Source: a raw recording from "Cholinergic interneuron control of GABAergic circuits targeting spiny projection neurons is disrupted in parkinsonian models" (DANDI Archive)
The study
The authors ask how striatal cholinergic interneurons, which release acetylcholine, act on GABAergic interneurons that regulate spiny projection neurons, comparing healthy mice with Parkinson's disease models.

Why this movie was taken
It is one of many repeated trials imaging electrically evoked acetylcholine release in control and Parkinson's-model slices; nobody chose it for what it shows. This is a control C57BL/6 male (mouse 3, slice 1, field 3, trial 2), in a live 280 µm sagittal slice. Two-photon imaging of GRAB-ACh3.0, a membrane sensor that brightens when it binds extracellular acetylcholine. Left: fluorescence, fixed contrast. Right: dF/F against the 3 s before the pulse, -20% (black) to +150% (white). The field is a 50 µm disc, 0.13 µm per displayed pixel; black corners and central dot are unscanned, and fine flicker is photon noise. The clip runs 0 to 9.658 s, 189 frames about 51 ms apart. One electrical pulse is logged at 4.95 s, from a bipolar electrode outside the field. Frames are smoothed in time (1-2-1 over 3 frames) and space, the right panel more heavily; motion and bleaching are uncorrected. Any drug in this trial is not specified. No structures are labelled.

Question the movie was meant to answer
Does the sensor signal change around a single pulse in control striatum and, if so, when, where and for how long?

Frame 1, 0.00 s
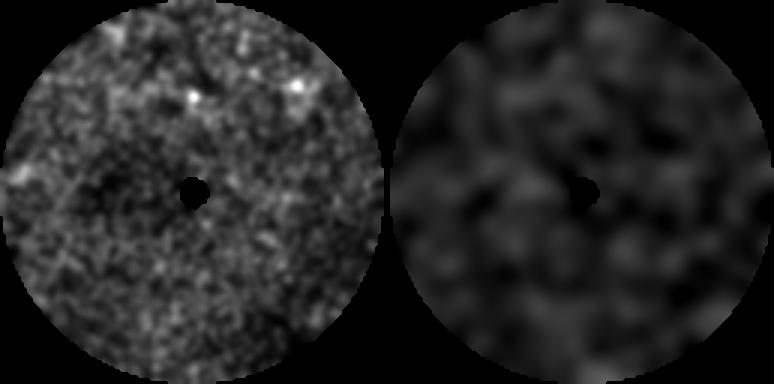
The striatal neuropil here is a dense felt of spiny-projection-neuron dendrites, local axons and glial processes, threaded by the axons of cholinergic interneurons. These interneurons are only a few percent of striatal neurons, yet their huge arbors supply most of the local acetylcholine. In slices they commonly fire on their own, so the ambient level reflects release set against removal. In one model of striatum, diffusion ends each local peak within milliseconds, while acetylcholinesterase mainly limits longer-range spread and the pooled ambient level [PMC8878708]. GRAB-ACh3.0, a modified muscarinic receptor on the cell surface, brightens on binding acetylcholine; it reports transmitter reaching membrane, with its own binding and unbinding times added. The coming pulse should depolarize axons near the electrode and test how much acetylcholine they release and how quickly it is cleared.

The tissue is now at rest, almost five seconds before stimulation. Sensor-bearing membrane gives a dim, fine-grained signal throughout the field, as expected of processes too thin to resolve. The darker patch beside the centre is probably a soma or fibre bundle with little sensor membrane, and the few bright spots could be strongly expressing processes or autofluorescent granules. The dF/F map stays near zero, its faint mottling within what photon noise would give, so no release event stands out. Steady tonic acetylcholine would be hidden in this baseline.

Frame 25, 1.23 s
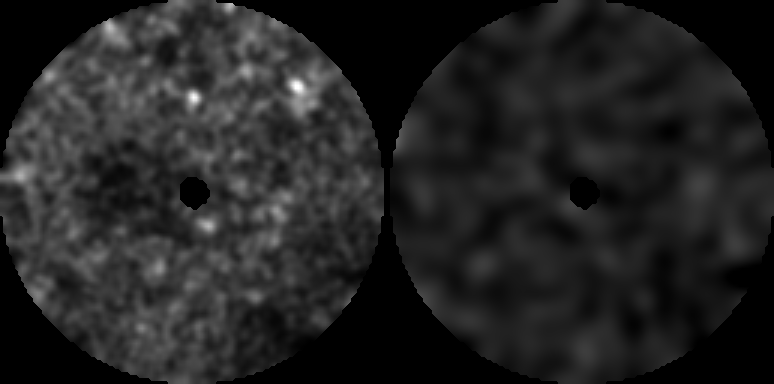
The tissue remained at rest, with no acetylcholine transient above the noise. The dF/F mottling rearranges from frame to frame without any patch brightening and fading in place. The sensor typically takes some hundreds of milliseconds or longer to dim after binding, so a field-wide release event should have persisted across neighbouring frames.

This does not mean the cholinergic axons are silent. If interneurons are pacemaking here, as they commonly do in slices, their unsynchronized spikes would probably merge into a steady ambient level, while release from single varicosities could be lost in the noise. The dF/F reference comes from 1.95 to 4.95 s, so values near zero this early suggest that ambient acetylcholine and sensor brightness are about the same now as just before the pulse, with no large drift or bleaching. The bright spots and the sensor-poor patch keep their places, so the same neuropil is still being sampled.

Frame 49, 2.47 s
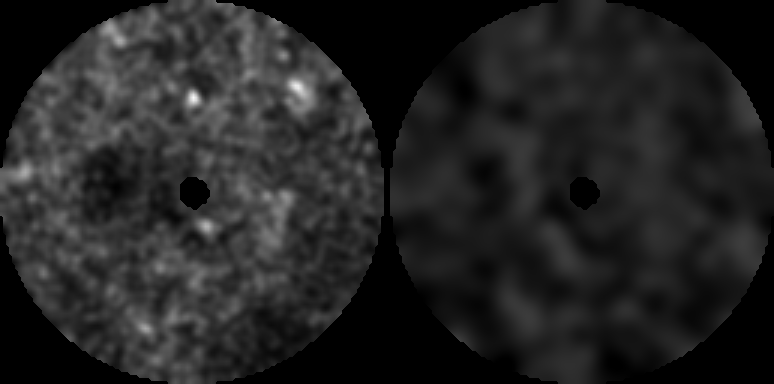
The striatal neuropil stayed at rest, with no acetylcholine transient rising above the noise. Faint patches in the dF/F map, such as those beside the centre at 2.26 and 2.47 s, did not grow or hold their place in neighbouring samples, so they look like photon noise rather than release from a varicosity. Any tonic release was probably balanced by acetylcholinesterase, leaving sensor occupancy steady. No large synchronized burst of the cholinergic interneurons is evident.

From 1.95 s the tissue is inside the reference window, so an average dF/F near zero is now partly built in; the absence of a coherent rise or fall is the more useful evidence. The sensor-poor patch beside the centre persists and is roughly 10 µm across, which would suit a spiny projection neuron's soma, although a small fibre bundle remains possible.

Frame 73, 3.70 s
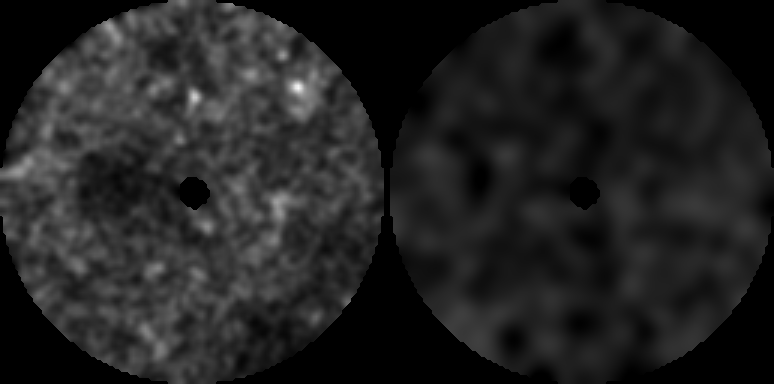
The striatal neuropil stayed at rest, and the acetylcholine level it senses held steady with the pulse still 1.25 s away. The strongest dF/F patch, near the field's edge at 3.08 s, was gone by the next sample about 0.2 s later and did not spread, so it is better explained by photon noise than by release from a varicosity.

Any background release therefore probably remains matched by its removal. In other striatal work, ambient acetylcholine acts on M2/M4 autoreceptors on cholinergic interneurons and restrains further release [PMC6587740]; such tone could be present here, but a dF/F signal cannot show its absolute level. The streak at the field's edge beside the sensor-poor patch persists through the interval, so it is a real structure rather than noise. It may be a neurite rich in sensor membrane, or it may owe its brightness to autofluorescence; steady light alone cannot separate these, and it does not mark locally high acetylcholine.

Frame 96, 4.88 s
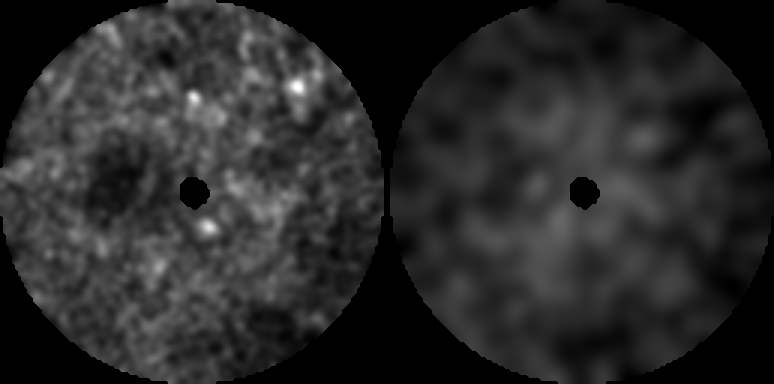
The neuropil stayed at its resting acetylcholine level until at least 4.67 s, then GRAB-ACh3.0 began to brighten broadly across the middle of the field at 4.88 s. Unlike the earlier flicker, the dF/F rise spans tens of micrometres and many unresolved processes, reaching roughly 20-30% in places, while much of the rim stays near baseline. The sensor-poor patch also stands out more clearly as membrane around it brightens.

This is probably the first trace of evoked release rather than activity preceding the pulse. The three-frame smoothing mixes in the next frame, which should straddle the logged 4.95 s stimulus. If the disc is scanned in a spiral, the centre may simply have been sampled after the pulse and the rim before it, so the central pattern need not mark a release hotspot. Spontaneous synchronized release or a small timing offset remains possible. Synchronous spikes in cholinergic axons would briefly outpace acetylcholinesterase; a larger, field-wide rise next would support that.

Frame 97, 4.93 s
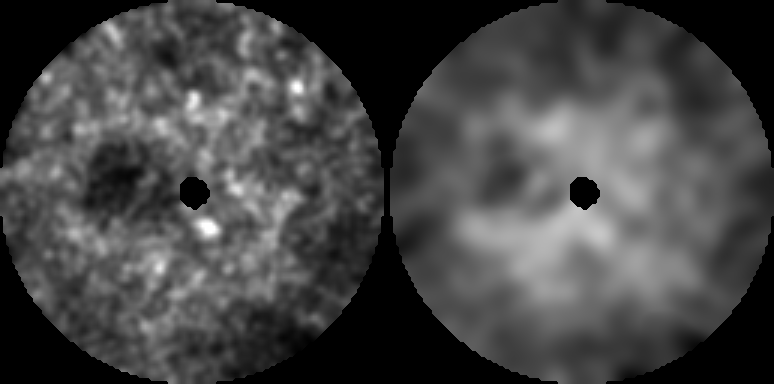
The cholinergic axons are now releasing acetylcholine together across the neuropil. GRAB-ACh3.0 rises from about 20-30% to roughly 60-100% dF/F through the middle of the disc within one 51 ms frame, and the rim begins to follow. This supports the earlier reading of evoked release. The pulse probably fired many axons almost at once, and calcium entry at their varicosities released vesicles faster than the tissue could clear them. Direct axon firing and rapid synaptic recruitment of the interneurons cannot be separated here.

The brightening is broad, as expected if closely spaced varicosities and short-range diffusion blend together. Its roughly concentric falloff toward the rim fits scan timing and temporal smoothing better than a release hotspot. The sensor-poor patch brightens too, but by only about a third while the neuropil around it gains about 60%. That suits a soma interior with no extracellular acetylcholine or surface sensor to report it, its small signal coming from membrane or neuropil above and below, although the dF/F map also understates change in such dim areas. Sensor binding speed also limits this rise, so release itself was probably faster.

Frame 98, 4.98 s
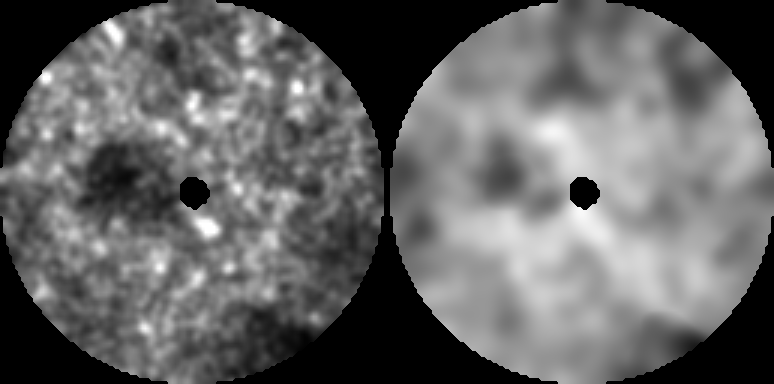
The cholinergic axons have now raised acetylcholine across essentially the whole neuropil. GRAB-ACh3.0 near the centre climbs to about 105% dF/F on average, with the brightest patches at 130-140%, while the rim jumps from about 15-35% to 45-90%. The rim repeats, about one frame later, the centre's earlier rise. This delay supports scan timing and smoothing over a wave spreading outward, and probably reflects near-simultaneous release from many varicosities.

The centre's gain is smaller than in the previous frame, as expected for an almost step-like rise blurred over three frames. The release itself may already be over: a single pulse typically drives vesicle fusion for only milliseconds. The sharp peaks beside release sites probably collapse as fast by diffusion, leaving acetylcholinesterase to limit the pooled transmitter, so bound sensor may outlast the transmitter.

The presumed soma beside the centre and a second sensor-poor area at the rim respond about half as strongly as the neuropil. Their residual light probably comes largely from background or internal sensor, which extracellular acetylcholine cannot modulate, so their low dF/F need not mean less acetylcholine around them.

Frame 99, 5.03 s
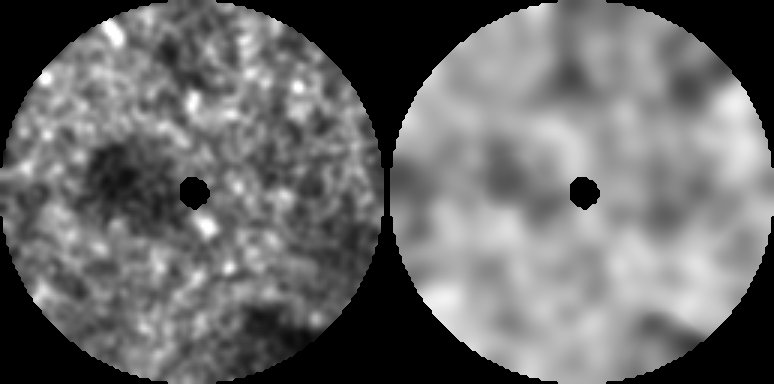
The acetylcholine response has reached its peak over the field as a whole: the central neuropil is already past its maximum while the rim catches up. GRAB-ACh3.0 near the centre has slipped from about 105% to 90% dF/F on average, whereas the rim has climbed from about 70% to 90%. The centre and rim have therefore evened out, which further weakens a release hotspot in the centre and fits one nearly synchronous release first sampled slightly later at the rim.

Diffusion and acetylcholinesterase have probably already removed much of the free transmitter, leaving sensor occupancy to set the signal. The central fall is several times larger than the frame-to-frame noise of that area, so acetylcholine has probably begun to leave the sensor there. Autoreceptor inhibition need not be invoked, because a single pulse's release is normally self-limited.

The presumed soma remains a weak responder, at roughly 45-55%, supporting a lasting difference in sensor membrane there.

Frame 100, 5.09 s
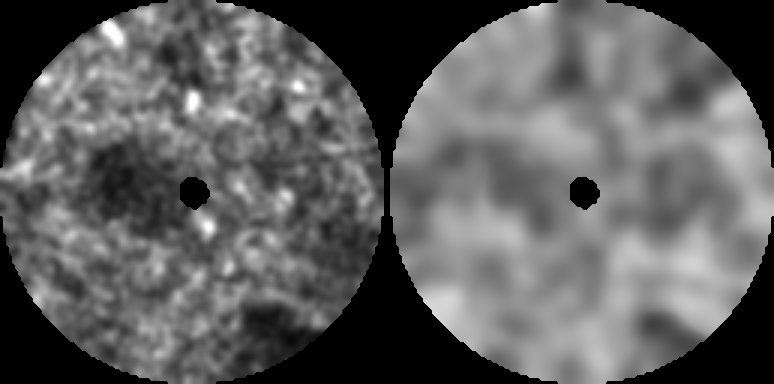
The acetylcholine response has begun to decay: transmitter is leaving the sensor faster than any new release can replace it. GRAB-ACh3.0 falls through most of the neuropil, from roughly 85-120% to 65-95% dF/F around the centre, and the brightest rim areas dim too. The central dip at 5.03 s has therefore continued and spread, which favours true decay over noise and is too fast for ordinary bleaching.

Acetylcholinesterase has probably already cut the free transmitter sharply, so this fall mainly follows unbinding from the sensor, with any lingering or diffusing acetylcholine slowing it. Clearance itself is likely faster than the dimming. No part of the field shows a sustained second rise, so there is no sign here of prolonged or recurrent cholinergic firing.

The presumed soma stays near 40%, barely changing, consistent with its little responsive membrane. Stronger patches largely keep their places, perhaps reflecting sensor distribution, although overlapping temporal smoothing also preserves noise between neighbouring frames.

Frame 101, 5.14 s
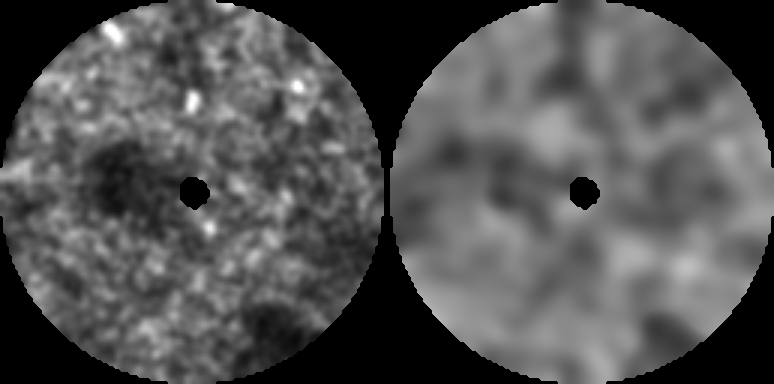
The neuropil keeps losing its evoked acetylcholine signal, with no sign of further release. GRAB-ACh3.0 falls from roughly 65-95% to 45-75% dF/F over most of the field, about a fifth in one frame, so diffusion and acetylcholinesterase are probably keeping free transmitter low while the bound sensor empties. The loss occurs nearly everywhere at once rather than sweeping across, as expected if every part of this dense tissue clears its acetylcholine locally. The absence of a gradient does not exclude longer-range diffusion, however, because the released pool probably extends well beyond this small field.

If this pace held, the time constant would be about 220 ms. That is at the fast end of the sensor dimming I described earlier, so unbinding probably limits the fall, although a slower tail could still follow.

The presumed soma now dims too, from about 45% to 30%, so its weak signal probably includes some responsive membrane or out-of-focus neuropil. The patches that remain brighter beside it could reflect sensor distribution or noise.

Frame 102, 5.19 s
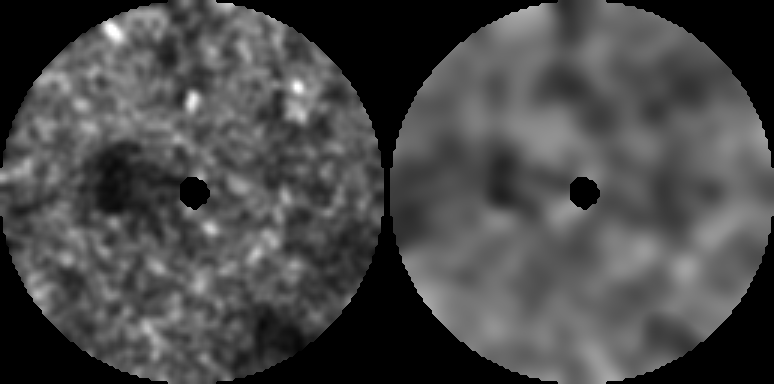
The neuropil continues to lose its acetylcholine signal, a little more gradually. GRAB-ACh3.0 falls from roughly 45-75% to 35-60% dF/F across most of the field, with some brighter patches still above that. The loss remains widespread, with no sweep across the tissue or renewed rise, so the cholinergic axons show no sign of a second synchronized release. The smaller step is what a roughly exponential emptying of the sensor would give; one frame cannot show whether a slower phase, fed by lingering acetylcholine, has started.

This tail probably outlasts the signal that matters to fast nicotinic receptors. In other striatal work, these receptors excite some GABAergic interneurons within milliseconds, so the dimming sensor should not be read as the duration of that drive.

The presumed soma has fallen to about 10-20%, tracking the surrounding decay and strengthening the case that its small response came from responsive membrane or out-of-focus neuropil.

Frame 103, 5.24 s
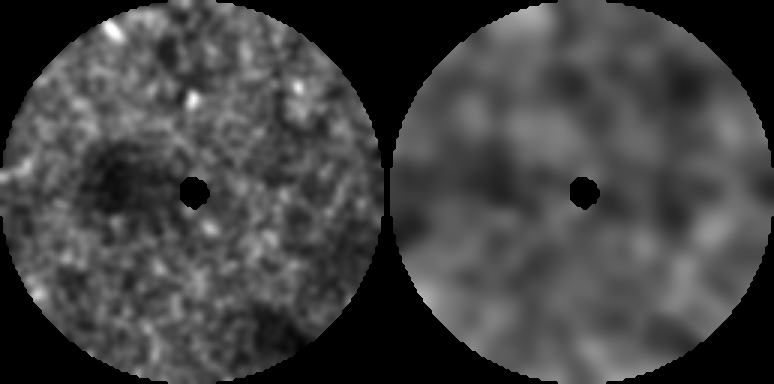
The neuropil is still emptying its sensor of acetylcholine, with no sign of new release. GRAB-ACh3.0 slips from roughly 35-60% to 25-50% dF/F across most of the field, leaving about two-fifths of the peak some 0.3 s after the pulse. One exponential with a time constant a little over 200 ms still describes the fall, so the slower tail I raised earlier has not separated out.

The drug status of this trial is unspecified, but this pace makes strong acetylcholinesterase block unlikely: in other striatal slices, an acetylcholinesterase inhibitor tripled the area of such transients and lengthened their decay [PMC13449880]. The axons therefore probably released one brief pulse that diffusion and local enzyme removed quickly. Muscarinic receptors on spiny projection neurons act through G proteins, so their effects could outlast the transmitter, but this sensor does not report them.

The presumed soma has levelled off near 10-15%, while scattered brighter patches remain within noise or uneven sensor distribution.

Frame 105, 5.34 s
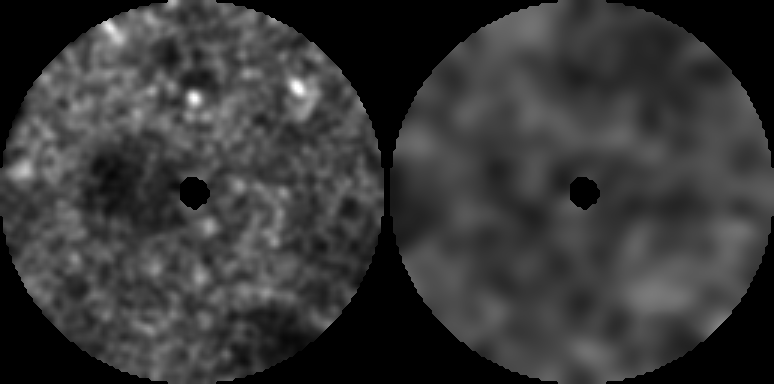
The neuropil is returning toward its resting acetylcholine level, and its axons have not visibly released a second pulse. GRAB-ACh3.0 falls over two frames from roughly 25-50% to 15-35% dF/F across most of the field. This keeps close to the earlier time constant of about 200 ms, so a slow tail from lingering transmitter is still not evident. One patch far from the presumed soma stays near 40-50%, but shared smoothing and noise could explain it as well as slower local clearance.

The presumed soma now barely stands out in dF/F, although its dark outline persists in fluorescence. The neuropil has dimmed toward it, as expected if the soma simply responded weakly.

In other striatal work, cholinergic interneurons often pause after synchronized activation. Here, a pause might show as a later dip below baseline, if their tonic release occupies enough sensor; no such dip has appeared yet.

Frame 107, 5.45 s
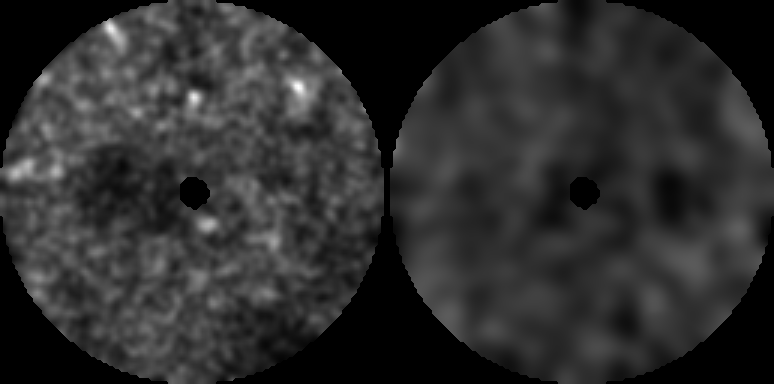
The neuropil has nearly returned to its resting acetylcholine level, with no further synchronized release from its axons. GRAB-ACh3.0 falls from roughly 15-35% to 10-25% dF/F across most of the field, about half a second after the pulse. The smaller absolute step still fits the roughly 200 ms decay, so acetylcholinesterase has probably kept free transmitter low while the last bound sensor empties.

The patch that stayed bright far from the presumed soma has dimmed to about 30-35% and broken up, which weakens slower local clearance there and favours noise on a shared decay.

A spot several micrometres across, on the other side of the centre from the soma, darkens over two frames to about 10% below baseline. A pause in tonic cholinergic firing should lower acetylcholine across these overlapping arbors, whereas the surrounding neuropil remains above baseline. The spot is therefore probably noise carried between frames by smoothing, not the start of a pause.

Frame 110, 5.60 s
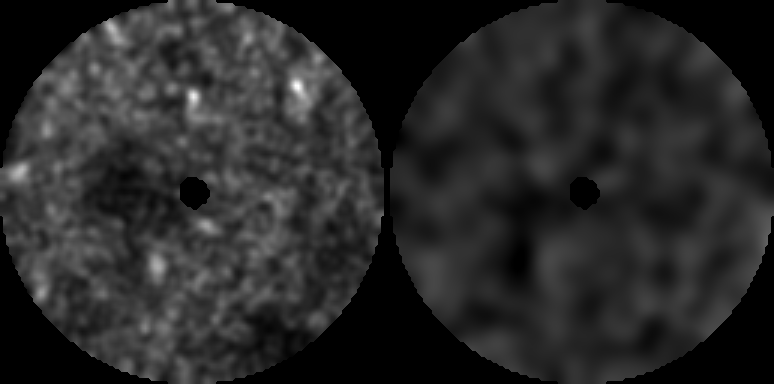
The neuropil has almost regained its resting acetylcholine level, with no second synchronized release. GRAB-ACh3.0 falls from roughly 10-25% to 0-20% dF/F across most of the field, about 0.65 s after the pulse. That still fits a decay of a little over 200 ms, although noise in any one patch is now as large as the remaining signal and could hide a weak tail. Any acetylcholine still being released is probably close to the pre-pulse balance with its removal.

The dark spot across the centre from the presumed soma has faded, supporting noise over a pause. A new spot just beyond the soma falls to about 15-20% below baseline over the last two frames, while a bright structure emerges beside it in fluorescence. The neuropil as a whole has not shifted sideways, so this pair is probably noise carried by smoothing; it is too local to show a pause in cholinergic firing. A pause would need a lasting, field-wide dip.

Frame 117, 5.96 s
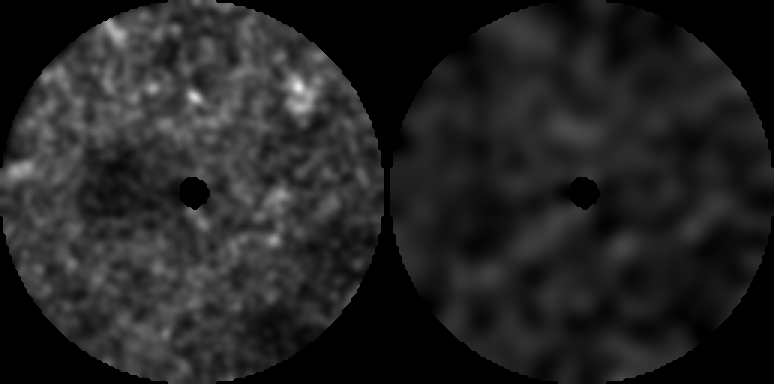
The neuropil has returned to about its resting acetylcholine level one second after the pulse, and its axons show no second synchronized release. GRAB-ACh3.0 slips from roughly 0-20% to within about 10% of baseline over most of the field. A 200 ms decay would leave only about 1% of the signal by now, so no slow tail of lingering transmitter is evident. Acetylcholinesterase has probably restored the balance with any tonic release.

A lasting field-wide dip, the sign expected of a pause in interneuron firing, has not appeared. That does not exclude a pause: tonic acetylcholine may occupy too little sensor for its loss to show, or the last of the decay may have masked a brief one.

The dark spot beyond the presumed soma and its bright neighbour both faded within about 0.1-0.2 s, which favours noise over a lasting tissue shift. A faint band near the centre persists over the last three frames, but shared smoothing could carry it.

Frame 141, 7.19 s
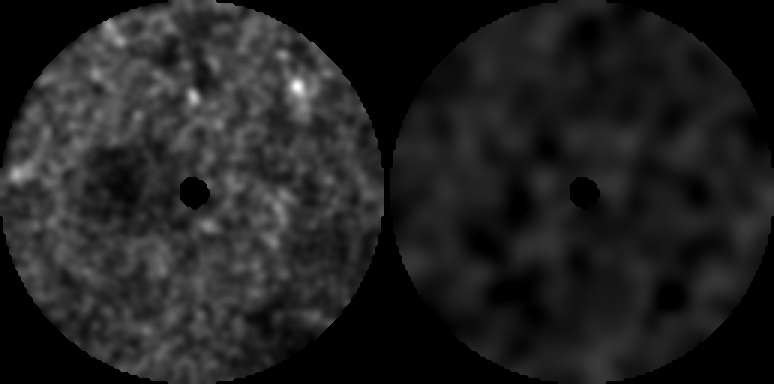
The neuropil has settled close to its resting acetylcholine level from about 1.2 to 2.2 s after the pulse, with no second synchronized release. GRAB-ACh3.0 sits about 2% below the pre-pulse reference on average, and the faint band near the centre was gone by 6.16 s, so it was noise rather than lingering transmitter. The deeper dark patches, such as one near the rim at 6.78 s, also vanish by the next sample about 0.2 s later. The small shortfall continues the slow loss of about 0.5% per second already present before the pulse, so it is probably bleaching rather than less acetylcholine.

In other striatal work, pauses in cholinergic interneuron firing often last around 200 ms [PMC8878708]. A pause that short, starting at the pulse, would have ended under the decaying signal and cannot be judged here. A large, lasting fall in ambient acetylcholine is unlikely, although a dip of a percent or so could escape notice. The presumed soma and bright structures keep their places, so the return toward baseline probably reflects clearance rather than sideways movement.

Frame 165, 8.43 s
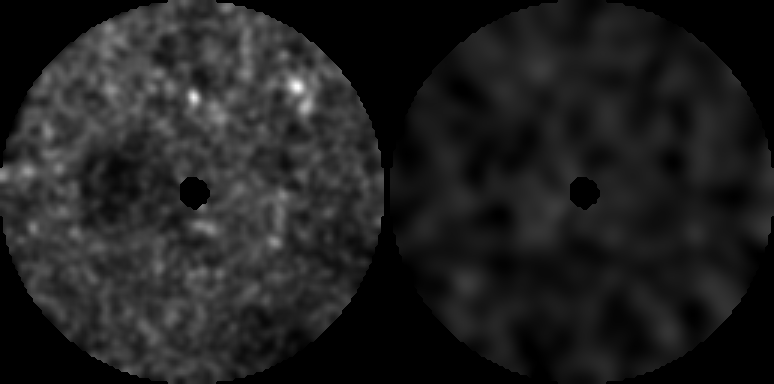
The neuropil stayed close to its resting acetylcholine level from about 2.2 to 3.5 s after the pulse, with no second synchronized release. GRAB-ACh3.0 averages 2-4% below the pre-pulse reference, on the same slow, bleaching-like decline as before, and the darkest dF/F patches, such as those beside the centre and near the rim at 8.22 s, do not persist into the next sample about 0.2 s later. A release even a tenth as large as the evoked one should have stood out from the field average, though a weaker or very local one could be missed.

In other striatal work, a rebound in firing can follow the cholinergic pause; no field-wide rise suggests one here. Quiet axons need not be fully recovered, however. Muscarinic autoreceptors can restrain release by inhibiting presynaptic calcium channels [PMC6587740], and vesicle pools may need time to refill; a single pulse cannot test either. The presumed soma and bright structures still hold their places, so the same tissue is being sampled.

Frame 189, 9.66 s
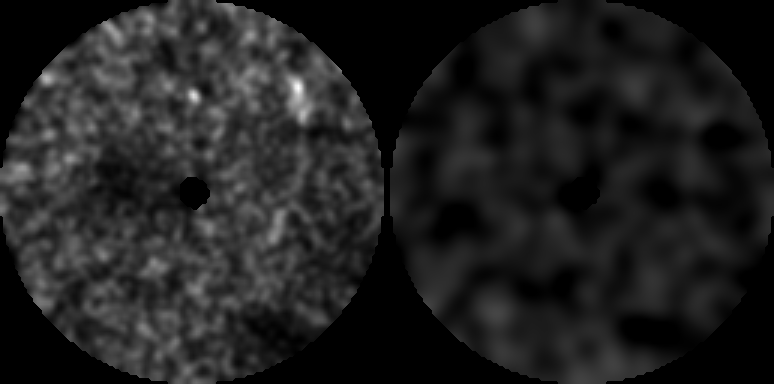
The neuropil stayed close to its resting acetylcholine level to the end of the recording, 4.7 s after the pulse, with no second synchronized release. GRAB-ACh3.0 ends about 4% below the pre-pulse reference, but this is a steady decline that began before the pulse, so it points to bleaching rather than a pause in release. Dark patches such as the one beside the presumed soma at 9.04 s do not last to the next sample. The deeper mottling at 9.66 s is probably noise, since the last frame has no successor to be averaged with. The soma and brightest structures remain in place.

In this trial, then, one pulse was followed by one field-wide rise that peaked within about 0.1 s, fell with a time constant of about 0.22-0.24 s and was gone by about 1 s. That fits near-synchronous release from many cholinergic varicosities and rapid removal by diffusion and acetylcholinesterase, with sensor unbinding probably setting much of the visible decay. The movie does not show whether the axons were driven directly, whether interneuron firing paused, or how the GABAergic interneurons responded.

